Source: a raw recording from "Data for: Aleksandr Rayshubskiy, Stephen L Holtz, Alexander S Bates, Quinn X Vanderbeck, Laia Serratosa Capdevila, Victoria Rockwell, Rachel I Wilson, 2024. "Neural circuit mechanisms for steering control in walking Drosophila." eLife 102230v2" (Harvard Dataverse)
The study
The deposit includes two-photon volumetric imaging of the central complex in living Drosophila, inferred to be tethered on a ball. There are 177 trials of 60.5 s, from four experimental and four control flies.

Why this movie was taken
It is trial 1 of experimental fly 22, one of many trials and not chosen for its content. Labels suggest GCaMP6f (brighter when calcium rises) in E-PG compass neurons and the ATP-gated channel P2X2 in P-EN1 neurons; controls appear to lack the P-EN1 driver. Top: green is channel 1 (inferred GCaMP6f), magenta the red detector (source unknown). Bottom: green dF/F of the same field, black-red-yellow-white for 0 to 3.2, relative to each pixel's 20th percentile. Inferred pump puffs (presumably ATP; dose and site unrecorded) at 5.6, 26.8 and 39.0 s. 250 frames, 0.2421 s apart. Each averages 3 volumes of 16 planes (nominal 5 µm step), so depths overlap. Smoothed, with no motion correction, so brain movement can also change dF/F. The neuropil is not named (possibly the ellipsoid body); scale and orientation are unknown. Walking is not shown.

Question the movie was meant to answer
Does the calcium signal in the inferred compass neurons change over the trial, where, and does any change relate to the puff times?

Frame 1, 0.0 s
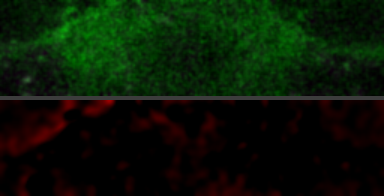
The compass neurons (E-PGs) are the fly's internal heading system. In other work, their dendrites tile the ellipsoid body in wedges, and their axons run to the protocerebral bridge. Recurrent excitation and broad inhibition confine activity to one "bump", whose position tracks heading. P-EN1 neurons receive input in the bridge and project back to the ellipsoid body with an offset, so when the fly turns, they push the bump around to match. Here P-EN1 cells probably carry P2X2, a cation channel that opens when ATP binds. A puff should depolarise them, and the question is whether the E-PGs, reporting calcium through GCaMP6f, respond by gaining, losing or relocating activity.

Before the first puff, due at 5.6 s, the labelled arbor is mostly near its own low calcium level. GCaMP6f fills a broad neuropil with two brighter flanks, a dimmer middle and thin processes leaving each side, but this resting pattern partly reflects how densely the arbors are packed and how much sensor they express. The dF/F is weak, with its clearest patch along and outside one upper flank, where slight brain movement could also produce it. No distinct bump is recognisable, although overlapping depths could blur one.

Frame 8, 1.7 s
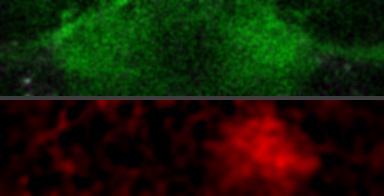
A subset of the compass neurons has become active on its own, well before any ATP is due, so the P2X2 puff cannot be the cause. Calcium climbs steeply between 1.5 and 1.7 s across the interior of one flank, the one opposite the earlier edge patch, to a dF/F of very roughly 1, while the other flank and the middle stay low. GCaMP6f is fast enough for a burst of firing to appear within one frame.

The brain jolts at about 0.5 to 1.0 s: the side processes, the specks and the edge patch all shift together, so the faint, patchy rise on this flank at 0.7 s is probably displacement and not early activity. By 1.5 s the tissue has largely settled back. The flank then brightens throughout while its outline and the neighbouring processes barely shift, so movement is an unlikely explanation for the main rise.

This could be the heading bump emerging or strengthening. In other work, bump amplitude often grows when the fly moves, but walking is not shown here. No active patch is seen travelling in from elsewhere.

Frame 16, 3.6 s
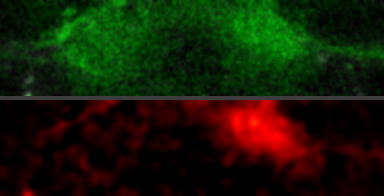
The compass neurons keep their activity on one flank for the full two seconds, which looks more like a sustained heading bump than a brief burst. Recurrent excitation could hold it there while broad inhibition keeps the opposite flank low, as it is here.

Within that flank the activity redistributes. Calcium first sags a little up to about 2.4 s. The lower part then falls back towards baseline by 2.7 s, while the upper part holds, becomes more compact and strengthens to a dF/F slightly above 1 by 3.6 s. This is probably a small shift of the bump to neighbouring E-PG wedges, as the fly's own P-EN input would produce during a turn; with walking hidden, that is a guess. No ATP is due yet, so this is spontaneous drift against which the puff must be judged.

A change of depth could contribute, since a side process sharpens and one bright speck gives way to another, but most landmarks stay in place.

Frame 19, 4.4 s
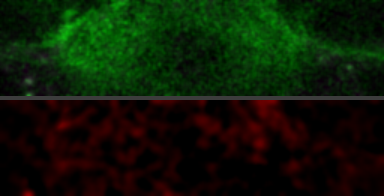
The active compass neurons fall nearly silent, ending about two and a half seconds of sustained activity on one flank. Calcium there drops from a dF/F slightly above 1 at 3.6 s, modestly by 3.9 s and then steeply, leaving only weak, scattered remnants by 4.4 s. GCaMP6f itself takes a few hundred milliseconds to decay, so firing probably fell off sharply within this interval.

The patch fades in place and no compact bump crosses the middle. The opposite flank stays within its usual flicker, so no replacement bump forms there and the loss shows no sign of releasing it from inhibition. The bump could have left through the cropped upper edge, or lost amplitude if the fly slowed.

The flank outlines stay nearly fixed, so movement is an unlikely main cause. This drop precedes the 5.6 s puff by over a second, so activity can both appear and collapse without ATP.

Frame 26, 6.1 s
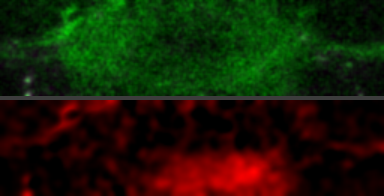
A new set of compass neurons switches on just after the first inferred puff. From 4.4 to 5.6 s the arbor has no distinct bump on either flank. Calcium then rises at 5.8 s in a broad arc across the lower middle, between the flanks, and by 6.1 s reaches a dF/F of about 1, strongest toward one side.

The timing fits ATP opening P2X2 in P-EN1 cells, which then excite E-PG wedges. Recurrent excitation and inhibition could confine that drive to one sector while the rest stays low. However, the bump appears there rather than travelling from its old site, and the 1.7 s rise was just as abrupt, so coincidence remains possible.

Thin processes outside one upper flank brighten from about 4.9 s, before the puff, probably through slight brain movement. Movement explains the broad arc less well, because the neuropil itself brightens there.

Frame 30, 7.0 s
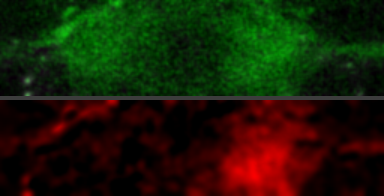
The active compass neurons now hand over to their neighbours, so activity moves through the neuropil instead of fading in place as it did before the puff. The arc across the lower middle persists to 6.3 s. Its middle part then weakens by 6.6 s while the stronger end holds, and from 6.8 s calcium spreads up the adjoining flank, which fills by 7.0 s to a dF/F still around 1 in its lower part. The flank appears to be the one active before the puff.

A trailing edge that falls as the leading edge rises is what a travelling heading bump should show. P-EN1 cells could produce it by exciting E-PG wedges ahead of the bump, with inhibition silencing those behind. Whether ATP or the fly's own turning drives them is unclear: the shift comes about a second after the puff, and walking is hidden.

Processes beside both flanks brighten slightly at 7.0 s, suggesting some brain movement, but that would not easily explain the paired rise and fall inside the neuropil.

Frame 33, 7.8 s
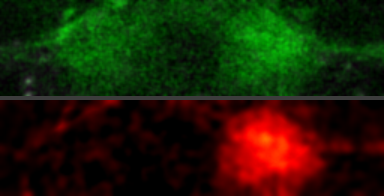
The compass neurons complete the handover to this flank, and their activity gathers into the strongest, most compact bump so far. Calcium fills the upper flank by 7.3 s, but the move is uneven: at 7.5 s the lower part is still among the brightest. Only by 7.8 s does the peak sit in the centre and upper part, reaching a dF/F of roughly 1.5, while the lower margin weakens and the middle and opposite flank stay low.

E-PGs in the new sector probably reinforce one another while broad inhibition trims the edges; faster walking could also raise the amplitude. The bump is now back near its pre-puff place, so if ATP displaced it to the lower middle, that displacement did not last. The fly's own turning would explain the path equally well.

The edge processes dim slightly as the flank brightens, which makes brain movement an unlikely main cause.

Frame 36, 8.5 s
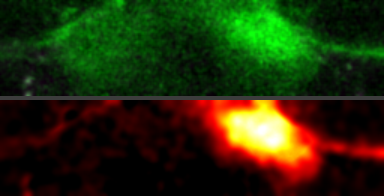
The compass neurons drive this bump to its highest amplitude yet while it continues along the same path, from the lower flank toward the upper edge. The rise comes in two steps: dF/F reaches a little above 2 by 8.0 s, its peak barely changes to 8.3 s, then it jumps to about 3 by 8.5 s. The lower flank meanwhile falls back toward baseline and the upper part fills, reaching the cropped border, so some active wedges may lie out of view.

Growth on the leading side with silencing behind suggests that recurrent excitation is recruiting E-PGs ahead while inhibition clears those left behind. Faster walking or turning could supply the extra drive. Lingering ATP might too, but nearly three seconds after the puff that link is weak.

The process leaving this flank also brightens and sharpens, perhaps as calcium rises in an active E-PG neurite. Processes on the opposite side change shape too, so a slight depth shift may contribute, but hardly explains a doubling confined to one flank.

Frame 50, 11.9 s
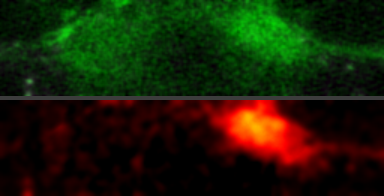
The compass neurons stop carrying their activity along the flank and instead raise, then gradually lower, its strength, with only a slight sway. Calcium exceeds the top of the dF/F scale (3.2) from 8.7 to about 10 s, and at 9.7 s activity also reaches slightly toward the midline along the cropped upper border. As it weakens, the bump dips a little down the flank at about 10 to 11 s and returns, as a small turn and counter-turn could produce. It falls stepwise to a little under 2 at the peak by 11.9 s, while the opposite flank stays low. This two-second decline is slower than GCaMP6f's own decay and far gentler than the 4.4 s collapse, so firing probably tapers while recurrent excitation still holds the bump.

A fly that slows and keeps a nearly steady heading could produce this. Fading P-EN drive is also possible, but the peak came more than three seconds after the puff, so a direct ATP effect is doubtful.

The process leaving this flank brightens and fades with the bump while the landmarks stay within about a pixel, which strengthens the reading that it is an active E-PG neurite, although a depth shift could contribute.

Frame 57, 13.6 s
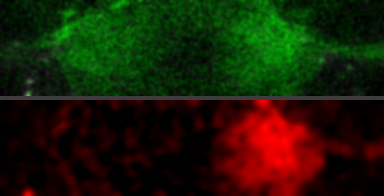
The compass neurons hold their bump for another second, then begin handing activity back down the same flank, reversing the path taken between 7 and 8.5 s. The earlier decline stops: peak dF/F recovers slightly to about 2 by 12.4 s and is still near that at 13.1 s, so the taper was not the start of a collapse. By 13.4 s the upper part weakens while the previously quiet lower flank lights up, and by 13.6 s activity is a broad patch at a dF/F of about 1, reaching the lower margin.

E-PGs in the lower wedges are probably being recruited as the fly turns the opposite way, though walking is hidden. Calcium still decaying in the upper wedges, plus averaging of volumes, could make the moving bump look broader than the firing is. Opposite-flank landmarks barely shift, which argues against movement as the main cause. With the last puff nearly eight seconds past, ATP is an unlikely trigger.

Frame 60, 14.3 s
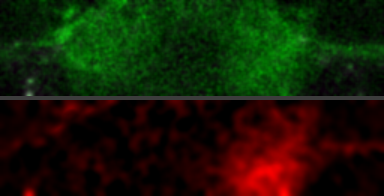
The compass neurons complete the handover down the flank, so the broad patch at 13.6 s was a bump in transit. Calcium in the upper part drops steeply by 13.8 s, roughly halving within one frame, while the lower part stays near a dF/F of 1. From then to 14.3 s the activity settles close to the lower cropped margin, with only weak, patchy signal left above. So fast a fall suggests that firing in the upper E-PG wedges had nearly stopped, probably through broad inhibition once the lower wedges took over.

The bump has moved without regaining its earlier strength of about 2. Weaker drive could explain that, but some active wedges may lie beyond the crop. Its edge spills faintly into the lower middle, the site of the post-puff arc, at 13.8 to 14.1 s and then withdraws, so the bump itself stops at the flank's base. The flank process dims with the upper part, and the outlines barely shift, which favours a real change over movement.

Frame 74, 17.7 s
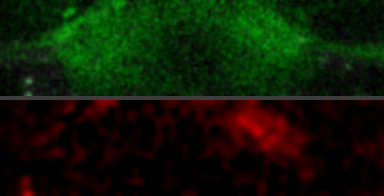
The compass neurons let their bump weaken, then rebuild it at low amplitude higher on the same flank. At 14.8 s calcium spreads back up the flank while the lower part stays near a dF/F of 1, so the activity had not fully settled below. By 15.6 s both parts are close to baseline, with only faint remnants low down. A weak patch appears in the upper half at 16.0 s, dims at 16.5 s and gathers again by 17.7 s to roughly 0.7, while the lower flank falls silent.

Weak drive to the E-PGs, as in a fly that is barely walking, could let the bump fade without losing its sector, and a small turn could then carry it upward. Nothing comparable lights up in the opposite flank or the middle. The specks beside the opposite flank shift slightly at 17.7 s, so movement may shape the patch's oblique edge, but its presence since 16.0 s favours real activity. Far from any puff, this is more spontaneous variation.

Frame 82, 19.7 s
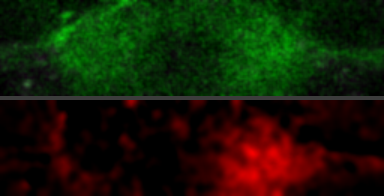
The compass neurons hand their activity back down the same flank, the second such descent since 13.4 s. The weak bump in the upper half first flickers, dimming at 18.0 to 18.5 s and recovering to a dF/F of roughly 0.7 by 19.0 s. At 19.4 s calcium spreads down to the lower cropped margin, and by 19.7 s the lower part leads at about 1 while the upper part fades. E-PGs in the lower wedges are probably recruited by P-EN input during a turn, with inhibition quieting those above. The slight gain in strength could reflect faster walking, but walking is hidden.

The brain does seem to move at 19.7 s: the side process and the specks beside the opposite flank shift together, so the streak along that process is probably displacement, not neurite calcium. Movement may exaggerate the final position, but the lower flank had already filled at 19.4 s, while those specks were still in place. The last puff was 14 s ago, so this looks spontaneous.

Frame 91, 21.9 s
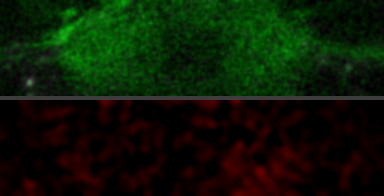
The compass neurons lose their bump over about a second and a half, and it fades within its own flank instead of moving to another sector. The lower part still leads at 19.9 s, with dF/F just under 1. The streak along the side process has gone by then, which confirms that it was displacement while the flank activity was real. By 20.4 s the peak sits nearer the flank's centre, so the second descent was brief. Calcium then spreads out and dims to roughly 0.6 by 20.9 s and is faint by 21.1 s. Only weak traces low in the flank remain at 21.9 s.

This decline is gentler than the 4.4 s collapse and slower than GCaMP6f decay alone, so E-PG firing probably tapers as excitatory drive weakens, perhaps because the fly slows or stops. The opposite flank and the middle show no rise above flicker, so no replacement bump is visible, although one could lie outside the crop. With the next puff about five seconds away, this is another spontaneous loss of activity without ATP.

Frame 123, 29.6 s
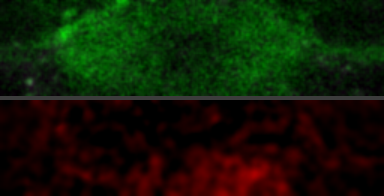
The compass neurons rebuild a bump and carry it farther round the neuropil than at any earlier time, then lose it, apart from a brief rebound just after the second puff. Calcium returns on the usual flank by 22.8 s, slides down it, and by 23.6 s spans the lower middle in a broad arc. This arc forms within about half a second, nearly 18 s after the last puff, so its shape alone does not mark ATP. The usual flank then falls silent as the bump moves on, reaching the lower part of the opposite flank at a dF/F slightly above 1 by 26.0 s. P-EN input during a turn could carry it there.

The bump is already fading and slipping back toward the midline when the puff comes, down to roughly 0.6 by 27.0 s. At 27.2 s, about 0.4 s after the puff, the fall reverses: calcium near the midline climbs back to almost 1 within one frame, then is lost by 28.4 s. A small ATP response riding on a dying bump is possible, but the rebound is weaker and farther from the usual flank than the first arc, so ordinary fluctuation is as likely. The edge streak at 28.4 s is probably movement.

By 29.4 s a patch near 0.9 appears at the base of the usual flank, and at 29.6 s a weaker one, about 0.6, lies there with some signal in the lower middle.

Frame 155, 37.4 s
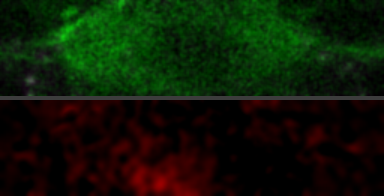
The compass neurons stay weakly active and their bump keeps changing sector, without building the strong, steady bump of 8 to 13 s. From the base of the usual flank at 29.6 s, calcium moves into the lower middle toward the opposite flank, at a dF/F of roughly 0.8 by 30.1 s. It holds there to 30.9 s, fades, and within half a second is back on the usual flank at about 0.6. It disperses by 32.3 s, returns faintly higher on that flank at 33.5 s, is lost in flicker at 34.7 s and reappears there faintly at 36.0 s. At 36.7 s the lower middle switches on again within about half a second, reaching roughly 0.9 by 36.9 s and fading to near 0.6 by 37.4 s.

When the lower middle leads, much of the usual flank falls to its floor, as broad inhibition between E-PG wedges would predict. These exchanges look more like one site fading while the other re-forms than like smooth travel, because little signal is seen between them. Low drive in a slow or resting fly could explain the instability.

The lower middle has now lit up about as abruptly as after the first puff, though somewhat more weakly, nearly ten seconds after the last puff, so a sudden rise there is not by itself a sign of ATP.

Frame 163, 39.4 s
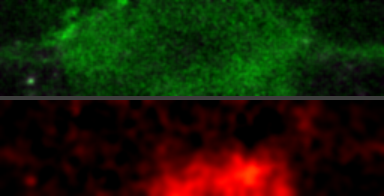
The compass neurons switch on a strong, broad arc in the lower middle within about 0.4 s of the third inferred puff, at nearly the same place and delay as after the first. Beforehand, the lower-middle bump fades by 38.1 s, and calcium rises only faintly on the usual flank to 38.4 s. At 39.1 s a weak arc lines the lower margin. By 39.4 s it reaches a dF/F of roughly 1.4, strongest toward the usual flank, while the upper neuropil stays low. Its peak lies at the same spot as that of the first arc, and no one-frame rise in this region has been larger.

This repeat strengthens the case that ATP opens P2X2 in P-EN1 cells, which excite particular E-PG wedges, with inhibition keeping the rest quiet. Proof is lacking: the lower middle has been active spontaneously, weak activity may precede this puff, and the second was followed only by a brief, weaker rebound nearer the midline.

The landmarks hold almost still while GCaMP6f brightens along the whole arc, so movement is an unlikely cause.

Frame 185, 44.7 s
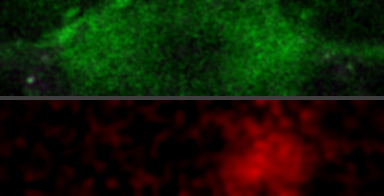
The compass neurons drive the post-puff arc to about twice the strength of the first one before it fades. Its peak, beside the usual flank, passes a dF/F of 2 at 39.6 to 39.8 s, second in the trial only to the 9 s bump, and a thin process along that flank's outer edge brightens with it. The landmarks hold still, so both are probably E-PG calcium. A pulse of P-EN1 excitation through P2X2 would produce such a surge.

The arc then shrinks toward the usual flank and falls to about 1 by 40.3 s, and by 41.1 s only weak, diffuse calcium remains there. This loss outlasts GCaMP6f decay alone, so E-PG firing probably tapers as P-EN1 drive wanes, perhaps as ATP disperses.

A weak bump regathers at the flank's base by 43.0 s, passes into the lower middle by 43.7 s at roughly 0.8, and is back on the flank by 44.5 s. P-EN input during small turns could swing it out and back.

After the first puff, a weaker arc instead led into a bump above 3 on the flank. Only the early arc repeats, so that later surge was probably not a fixed ATP effect.

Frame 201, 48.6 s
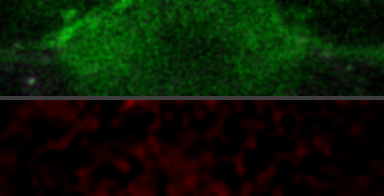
The compass neurons briefly carry their weak bump up the usual flank, then let it die away there. From 44.7 to 45.4 s calcium dims from roughly 0.8 to about 0.6. It regathers by 45.9 s in the centre and upper part, while the lower margin toward the midline falls, as P-EN input during a small turn could cause. By 46.7 s most of this is gone. A weak remnant reappears low on the flank at 47.4 s, dims by 47.9 s and is lost by 48.6 s, probably because excitation no longer sustains E-PG firing.

At 48.6 s the usual flank is near its floor, and the faint, diffuse signal in the lower middle is too close to flicker to call a new bump. The opposite flank is now the brighter one in GCaMP6f, yet its dF/F stays low, so that brightness mostly reflects resting fluorescence. The streak along its upper edge is probably slight movement. Nearly ten seconds after the last puff, this resembles the earlier spontaneous losses.

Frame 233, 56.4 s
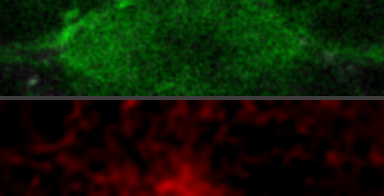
The compass neurons stay quiet for about four seconds, then form a new bump that moves into the lower middle and stays there. No patch stands out from flicker from 48.6 to 53.5 s. At 53.7 s calcium rises weakly at the base of the usual flank, and within half a second it is concentrated in the lower middle, slightly toward the opposite flank, at a dF/F near 1 by 54.2 s. It holds there for nearly two seconds, peaking a little above 1 at 55.2 to 55.9 s, while the usual flank drops to its floor. By 56.4 s it has dimmed to roughly 0.7 and lies nearer the midline.

Renewed excitation, perhaps as the fly moves again, could have restarted the E-PGs, with P-EN input shifting the bump and inhibition quieting the wedges left behind. The side-process streak at 53.7 s suggests movement, but GCaMP6f itself brightens in the lower middle afterwards.

Beginning nearly 15 s after the last puff, this bump matches the first post-puff arc in strength and speed of onset. It reaches only about half the strength of the third, and it is centred nearer the opposite flank than either arc. So activity in the lower middle does not mark an ATP response, though the exact spot beside the usual flank, and the timing, still might.

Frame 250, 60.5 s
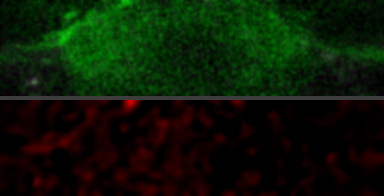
The compass neurons carry their last bump from the lower middle onto the usual flank, then let it die away. From just beside the midline at 56.4 s, activity sits at the flank's base by 57.1 s, at a dF/F still near 0.7, while the middle it left returns to baseline. By 57.8 s it spreads into the lower flank and dims to roughly 0.5. Since 55.2 s each position lies further the same way, as expected if P-EN input were shifting the bump during a turn. Faint streaks remain at 58.3 s, and none stands out from flicker by 59.0 s. GCaMP6f itself brightens at the flank's base at 57.1 s, which favours real activity; the spot on the upper border at 60.5 s is probably movement.

Over the trial, E-PG activity repeatedly appears, moves and fades without ATP. Arcs peaking at one spot follow the first and third puffs promptly, and the third is the strongest lower-middle event of the trial. The second is followed only by a brief, weaker rebound nearer the midline. This trial therefore suggests an ATP effect without establishing one by itself.

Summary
E-PG compass neurons represent heading as a calcium "bump". In other work, recurrent excitation and inhibition sustain it, and P-EN cells, whose outputs are offset from E-PG wedges, shift it during turns (PMC5440168). Here activity usually occupied one sector of the labelled neuropil, appearing, moving and collapsing without ATP. One flank switched on at 1.7 s and fell nearly silent by 4.4 s. Just after the first puff (5.6 s), an arc formed across the lower middle by 6.1 s. Activity then passed to the adjoining flank by 7.0 s and climbed above a dF/F of 3.2 by 8.7 s. It declined, descended the flank by 14.3 s, and then weakened and wandered until it was lost at 21.9 s. A new bump crossed the lower middle and reached the lower opposite flank by 26.0 s. It was already fading at the second puff (26.8 s), after which it rebounded briefly to almost 1 at 27.2 s. The third puff (39.0 s) was followed by an arc at 39.4 s that exceeded 2 by 39.6 s. Later activity was weak, apart from a lower-middle bump near 1 from 54.2 to 55.9 s, and was lost by 59.0 s.

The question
The movie answers partly. Calcium in the inferred compass neurons clearly changes, mainly in one flank and the lower middle. The main rises occur while the landmarks barely shift, which argues against movement, although brief jolts occur (0.7 and 19.7 s).

In this trial the link to the puffs is suggestive. Arcs peaking at the same spot follow the first and third puffs within half a second (6.1 and 39.4 s), and the third is the strongest lower-middle event of the trial. The second brings only a weaker rebound nearer the midline. Spontaneous lower-middle activity can start as suddenly (23.6, 36.7 and 54.2 s), but reaches only about 1.

Other trials strengthen the link. In one trial from each of the three other experimental flies, all 11 puffs were followed within about half a second by a rise at one fixed site per fly. In trials from two control flies, 13 puffs gave no consistent rise, although one control was sometimes active after a puff. So ATP acting on P-EN1 cells probably places the bump at a set location. The ATP dose and site and the flies' walking are not shown.

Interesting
1. The upper opposite flank never hosts a clear bump, despite substantial resting GCaMP6f, and its lower part does so only at about 26 s. The fly may have sampled few headings, or the crop and imaged depth may miss active wedges. The absence is fairly certain; its cause is not. Rotating a visual cue through 360° while imaging the whole structure would test this.

2. Puffs may place the bump at one spot whatever its position beforehand. A fixed pipette exciting the same few P-EN1 cells would do this. The second puff came while a bump was still present on the far side and had the weakest effect (27.2 s); inhibition from that bump may have resisted the push, but one case is not enough. Sorting puffs across trials by the bump's position and strength at puff onset would test it.

3. Amplitude alone does not fix how long a bump lasts. The strong flank bump stayed above about 2 from 8.0 to 13.1 s, mostly holding its sector, whereas the third arc passed 2 and fell to 1 within a second (39.6 to 40.3 s). A brief imposed P-EN1 pulse may fade unless walking or visual input supports it. With one example of each this is tentative; comparing puff-evoked and spontaneous bumps of equal amplitude, with walking tracked, would test it.

